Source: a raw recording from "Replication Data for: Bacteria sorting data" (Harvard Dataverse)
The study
Group A Streptococcus is carried by flow through a deterministic lateral displacement (DLD) device, a microfluidic pillar array that sorts particles by effective size. The deposit holds all videos and images of the bacteria in the device (device 1) and in batch.

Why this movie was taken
It is one of several short clips recording passages along pillar rows; other videos show outlets. The authors cropped it to about two rows, in what is inferred to be the section with the first critical diameter. Flow runs left to right. Large fixed circles are pillars; small moving objects are inferred to be bacteria or clusters. The species is non-motile, so movement is passive; whether cells were alive is not recorded. Top: transmitted light (probably brightfield), 40X by file name. Bottom: the same frames smoothed, with static background and pillar vibration subtracted; mid-grey is no change, dark and bright are optical contrast, faint pillar outlines are artefacts. No fluorescent marker or stimulus is recorded. All 76 frames are shown; frame interval, scale, strain and flow rate are unknown. The source is JPEG-compressed and enlarged 2x.

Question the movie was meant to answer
What path does an object take relative to the pillar rows, and does its position, orientation or shape change on the way?

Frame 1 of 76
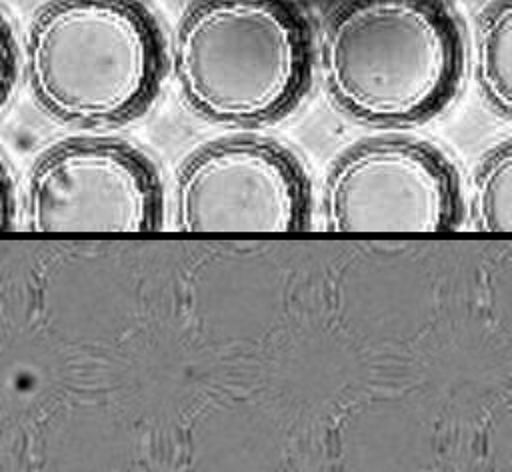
Group A Streptococcus is a non-motile coccus that divides along one axis. In other work, its daughters stay joined when the septal wall is incompletely cleaved, giving pairs, chains of varied length, and clumps. Here those passive particles ride left to right through a DLD array. In such arrays, the pillar rows are slightly tilted to the flow. A particle below the critical diameter follows its streamline and periodically slips between pillars into the next lane (zigzag), whereas a larger one is pushed off its streamline by each pillar and stays in its lane (bump). A chain has no single size: its effective diameter depends on whether it travels lengthwise, tumbles or is turned by shear near a pillar, so the movie probes path and orientation together.

At the start, one object, probably a small cluster, short chain or pair, sits upstream in the lane between the two rows, slightly toward the lower row and in the open space before the next pillar pair. It looks compact and nearly round, but individual cocci are unresolved, so an end-on or defocused chain would look similar. A much fainter spot one opening downstream may be a second, smaller object. One frame cannot yet distinguish bumping from zigzagging.

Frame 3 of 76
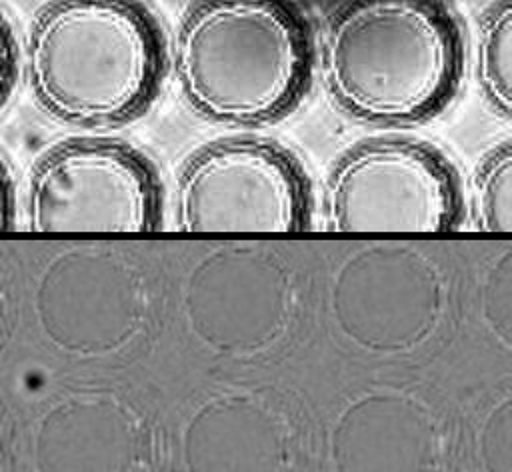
The flow is carrying the main object passively toward the constriction between the first upper and lower pillars. Over two frame steps it advances about 7% of the pillar spacing, with perhaps a very slight drift away from the lower row, toward mid-lane. That is what a particle following streamlines should do as they converge into a narrowing gap. At this stage a bumping and a zigzagging particle would look alike, because the pillar has not yet had a chance to displace it.

The object keeps its compact, round outline, with no elongation or separation into pieces. A small cluster or a pair would fit, but so would a short chain seen end-on, so the absence of visible tumbling does not exclude a chain.

The fainter spot downstream moves too, by roughly 15% of a spacing, into the second constriction, where the fluid is faster than in the open space around the main object. It is therefore a second carried object, perhaps a smaller or defocused cell or group, although the pillar's diffraction pattern is beginning to hide it.

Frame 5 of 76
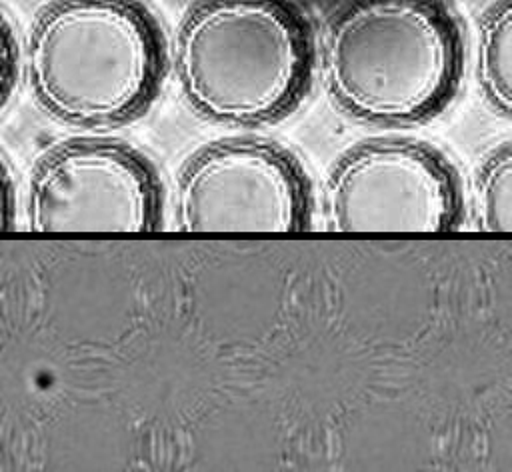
The flow keeps carrying the main object toward the first constriction at an almost unchanged pace, another 7% of the pillar spacing in two similar steps, while it edges very slightly toward mid-lane. Its dark centre still lies on the lower-row side, so it is probably following streamlines that bend over the shoulder of the lower pillar. No abrupt sideways push by a pillar is visible, and bump and zigzag remain undecided. The compact outline persists: shear has not visibly turned or stretched it, although an unresolved chain could still be rotating.

The faint spot ahead is now inside the second constriction and hard to separate from the pillar's diffraction pattern. A third object becomes visible nearly three pillar spacings downstream of the main one, on the lower-row side of the lane. It advances about 7% of a spacing, as fast as the main object, which fits its matching place in an open space before a pillar pair. It looks slightly elongated and oblique, so a pair or short chain is possible.

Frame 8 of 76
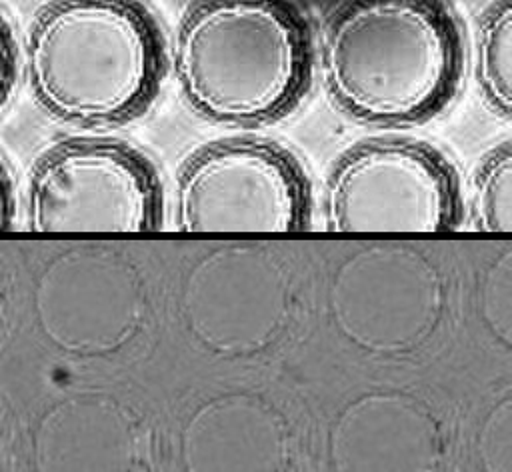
The main object is now being drawn toward the first constriction and seems to speed up slightly. It covers about 11% of a pillar spacing in three steps, the last a little longer than the others. That fits conservation of flow, since the same fluid must pass faster through a narrower gap. It also shifts about 3% of a spacing away from the lower pillar, toward mid-lane. Streamlines bending around the shoulder would do this, so the shift need not be a steric push, and bump versus zigzag is still open.

By the end the object looks paler and slightly more angular. A chain or pair beginning to rotate, or a change in depth, could explain this, but the neighbouring pillar's diffraction pattern could too, so no tumbling is established.

The third object, farthest downstream, approaches the fourth constriction and is about to leave view. A weak, oblique mark emerges from the second constriction between the second and third pillars. Its place and timing suggest that it is the faint spot that entered that gap, possibly a small cell or pair. Since the start it has covered about two-thirds of a spacing, while the main object has covered a quarter.

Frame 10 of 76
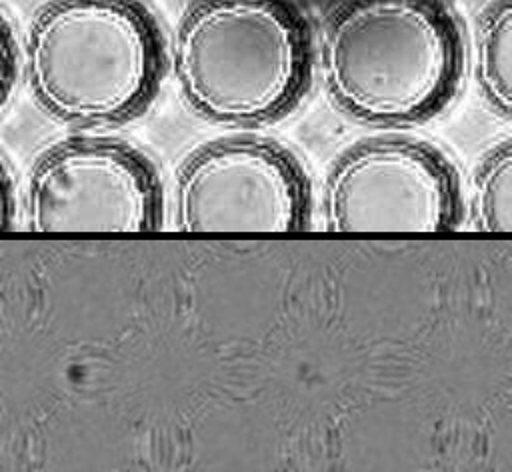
The main object is now accelerating into the first constriction, as fluid squeezed between two pillars should. It covers about 4% of a pillar spacing in the first step and 6% in the second, compared with under 4% per step before. It drifts only 1–2% further from the lower pillar and now sits close to the middle of the gap, still upstream of the narrowest point. This smooth centring suits streamline following better than a sudden push, but its exit on the far side must decide between bump and zigzag.

It stays compact; its paler leading side overlaps pillar-residual fringes, so rotation remains unproven.

The weak mark in the open space between the second and third pillars now resolves into two or three faint, irregular, oblique spots that travel together. A short chain or loose cluster therefore seems likelier than the small cell or pair suggested earlier. It advances roughly 10% of a spacing in two steps, much like the main object.

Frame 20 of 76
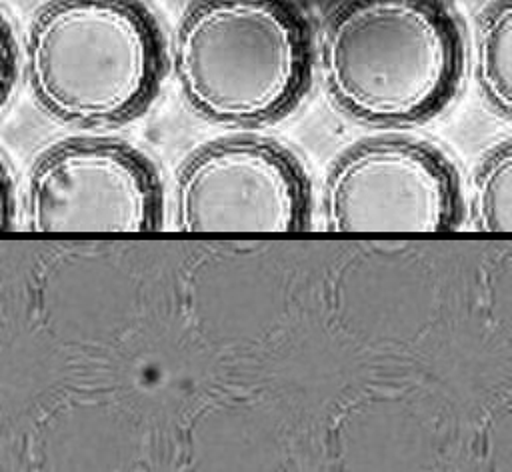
The flow carries the main object through the first constriction and into the open space beyond. It advances about half a pillar spacing, at roughly 5–6% per step inside the gap, then nearer 4% as the channel widens, so its speed follows the local flow. It leaves close to mid-lane with almost no net sideways shift. Neither pillar visibly deflects it inside the gap, as expected if it tracks a central streamline. One passage cannot separate bump from zigzag, since a zigzagging particle changes lane only once every several pillars.

The object looks taller across the flow in the gap, angular and mottled further on, then compact and round again. A pair, short chain or cluster rotating could do this, but fringes or a depth change could too; no lasting change in shape or breakup is evident.

A fainter companion, perhaps a smaller cell or pair, appears about a quarter-spacing ahead on the lower-row side, travelling almost in step. The irregular cluster farther downstream is swept through the third constriction, where the diffraction pattern hides it, and a faint spot on the far side by the end is probably the same cluster.

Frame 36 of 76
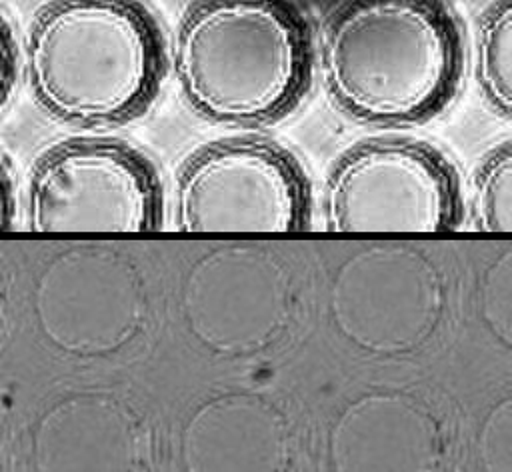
The flow carries the main object through a second constriction while it turns, which strengthens the case for a pair or short chain. From its round appearance it becomes a mild oval tilted about 50° to the flow, already in the open space, where pillar fringes are weak. Its long axis then swings to about 30–35° as it enters the gap. Streamwise stretching of the fluid there would align an elongated body this way. A rigid chain turning from a partly end-on view probably explains this better than deformation of its cocci.

It creeps at about 3% of a pillar spacing per step in the open space, reaches about 7% in the gap, and stays near mid-lane. Two passages without a lane change still cannot separate bump from zigzag.

The companion pulls ahead by more than half a spacing, then the distance shrinks as it slows beyond the gap, so the two are probably unattached. The irregular oblique cluster shows clearly again beyond the third constriction and leaves view, its parts still together. Upstream, a faint object enters and crosses the first gap. A dark, compact one then follows, close to the lower row, with a fainter spot beside it on its mid-lane side, perhaps a second cell.

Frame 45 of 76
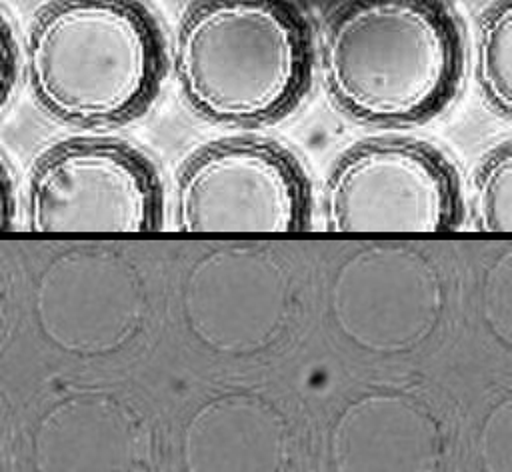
The main object leaves the second constriction and turns again, as a short, rigid chain or pair should in widening flow. Fluid there stretches sideways and compresses along the stream, and the object, about 30° to the flow in the gap, becomes mottled, then round, then an oval tilted about 40–45°. That is close to its posture before this gap but roughly 10° nearer the flow, so the constriction seems to turn it and the expansion to turn most of it back, without lasting deformation. It slows from about 6% to 3% of a pillar spacing per step and eases back about 4% toward the lower row, as diverging streamlines would carry it. Still in its lane, it leaves bump versus zigzag open.

The newer upstream object follows the lower pillar's shoulder, shifting about 10% of a spacing toward mid-lane while accelerating into the first constriction. Closer to the pillar than the main object was, it is likelier to feel its wall, but no contact is resolved. The faint spot at its side swings from across the flow to obliquely ahead; two joined cells of unequal contrast turning in the shear, or a separate cell in faster fluid, would do this.

The companion fades in the third constriction. A separate faint spot, perhaps a smaller or defocused cell, drifts between the first and second pillars.

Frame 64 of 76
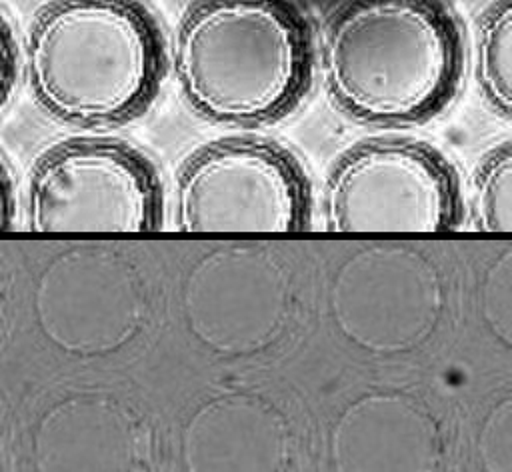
The flow carries the main object through a third constriction, and it turns again on the way in. Its oblique oval swings from about 40° to 34° to the flow as the stream converges, as before the second gap. It speeds up to about 7% of a pillar spacing per step in the gap, where it looks drawn out along the stream although fringes blur its outline, then slows to 3–4% as it becomes mottled and nearly round. At the matching point after the second gap it was already an oblique oval, so the turning is not repeated exactly. It ends on nearly the same lateral line, so still no lane change.

The second dark object clears the first gap, falls back about 5% toward the lower row and rises again into the second. It had risen about 13% on entry, so at matching points either side of the first pillar it ends about 6% further from the lower row. A push off its streamline by that pillar would do this. The faint spot between the two dark objects keeps its own line to within about 1–2% over one spacing, but it runs on a different streamline, so the cause stays open.

That faint spot passes the second gap and looks oblique, perhaps another pair. The companion emerges beyond the third constriction and leaves.

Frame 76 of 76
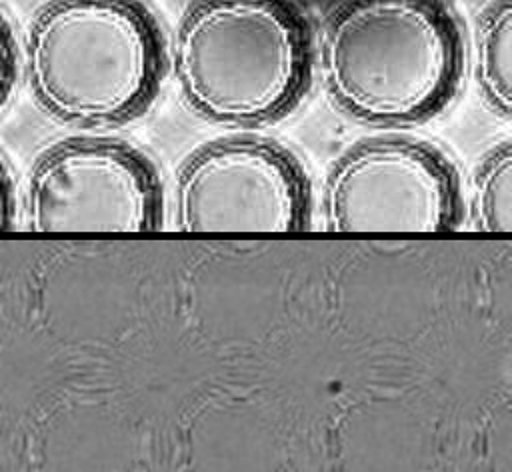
The flow carries the main object up to the fourth constriction and out of view, still in its original lane. It advances about 3–4% of a pillar spacing per step, then over 4% as streamlines converge, rising about 4% toward mid-lane. It stays nearly round across this open space, at most faintly drawn out along the flow, without the tilted oval seen after the first two gaps. Regular reorientation at every expansion is therefore unlikely; a pair or short chain may be turning irregularly, or now lie nearly end-on.

The second object leaves its gap at nearly 10% of a spacing per step, slows to about 4%, and is speeding up again. It falls back about 7–8% toward the lower row, to the same line, within about 1%, that it held after the first gap. The second pillar therefore adds no visible net push, while the shift gained at the first is kept. Bumping onto a stable path would look like this, and so would following a closed streamline. It is paler and drawn out in the gap, compact afterwards, with no breakup. Another faint oblique object, perhaps a pair, enters upstream on the lower-row side.

Neither object changes lane, so three complete passages fit bumping, or zigzagging between lane switches.

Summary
Group A Streptococcus cannot swim, so flow carries its cells, pairs, chains and clumps through the array. In DLD, small particles follow streamlines and periodically change lane, while larger ones are held in their lane by the pillars [PMC7770818].

Here the main object, probably a pair, short chain or small cluster, is in view from frame 1. It passes three constrictions (roughly frames 10–20, 30–40 and 50–60) and leaves at about frame 76. It advances about 3–4% of a pillar spacing per step in open spaces and 6–7% in gaps, as flow conservation predicts. It stays near mid-lane, changes apparent shape, and is twice an oblique oval (around frames 23–31 and 42–50), which suggests rotation of a rigid elongated body.

A second, smaller-looking object enters closer to the lower row at about frame 34, at first with a fainter spot at its side, clears two gaps and is approaching the third pillar pair at frame 76. Several fainter objects travel separately. They include an irregular cluster that crosses the second and third gaps (frames 1–29). No lane change, sticking or breakup is visible.

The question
This movie answers the question partly. On path, the answer is clear over this short distance: the main object follows the lane between two pillar rows, swaying by up to about 7% of a spacing (frames 1, 5, 20, 45 and 76). The second also keeps its lane (frames 45–76). Three passages cannot by themselves separate bumping from zigzagging between lane switches. The deposit labels the clip "displaced", so its authors presumably counted it as bumping; objects in three other clips with that label also keep their lane.

On orientation, a change is likely: the main object goes from round to an oval about 50° to the flow, turns to 30–35° entering the second gap, lies at 40–45° after it, and is nearly round at frames 64–74. Turning is therefore not shown to be regular. Lasting deformation is not seen. Individual cocci, rotation in depth and true size are unresolved, and pillar fringes blur shapes inside gaps.

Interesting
1. The main object is the slowest of those followed. It covers two spacings in about 45 frames, against about 34 for the second object, 34–37 for two faint ones and 26 for the irregular cluster. The cluster runs near mid-lane like the main object, so lateral position alone does not explain this. Faster objects may ride nearer mid-depth, or the larger one may be slowed by nearby walls. The speed difference is fairly sure, the cause unsure. Depth-resolved tracking with beads of known size would test it.

2. The second object shifts about 6% of a spacing away from the lower row across the first pillar, at matching positions (frames 41 and 58), and less than 1% across the second (frames 58 and 75). The main object shifts about 4% across the first, then stays within about 1%. A push by the first pillar onto a stable path is possible, but two faint objects keep to repeating lines without resolvable steady drift, so closed streamlines could also hold the path. Confidence is low. Tracking many cells and small tracer beads over a full array period would separate these.

3. The objects seen entering (about frames 22, 34, 60 and 67, and the main one at frame 1) are all on the lower-row side of mid-lane. Upstream pillars may concentrate bacteria there, or the sample may be too small. Confidence is low; entry positions of hundreds of chains, sorted by length, would test it.

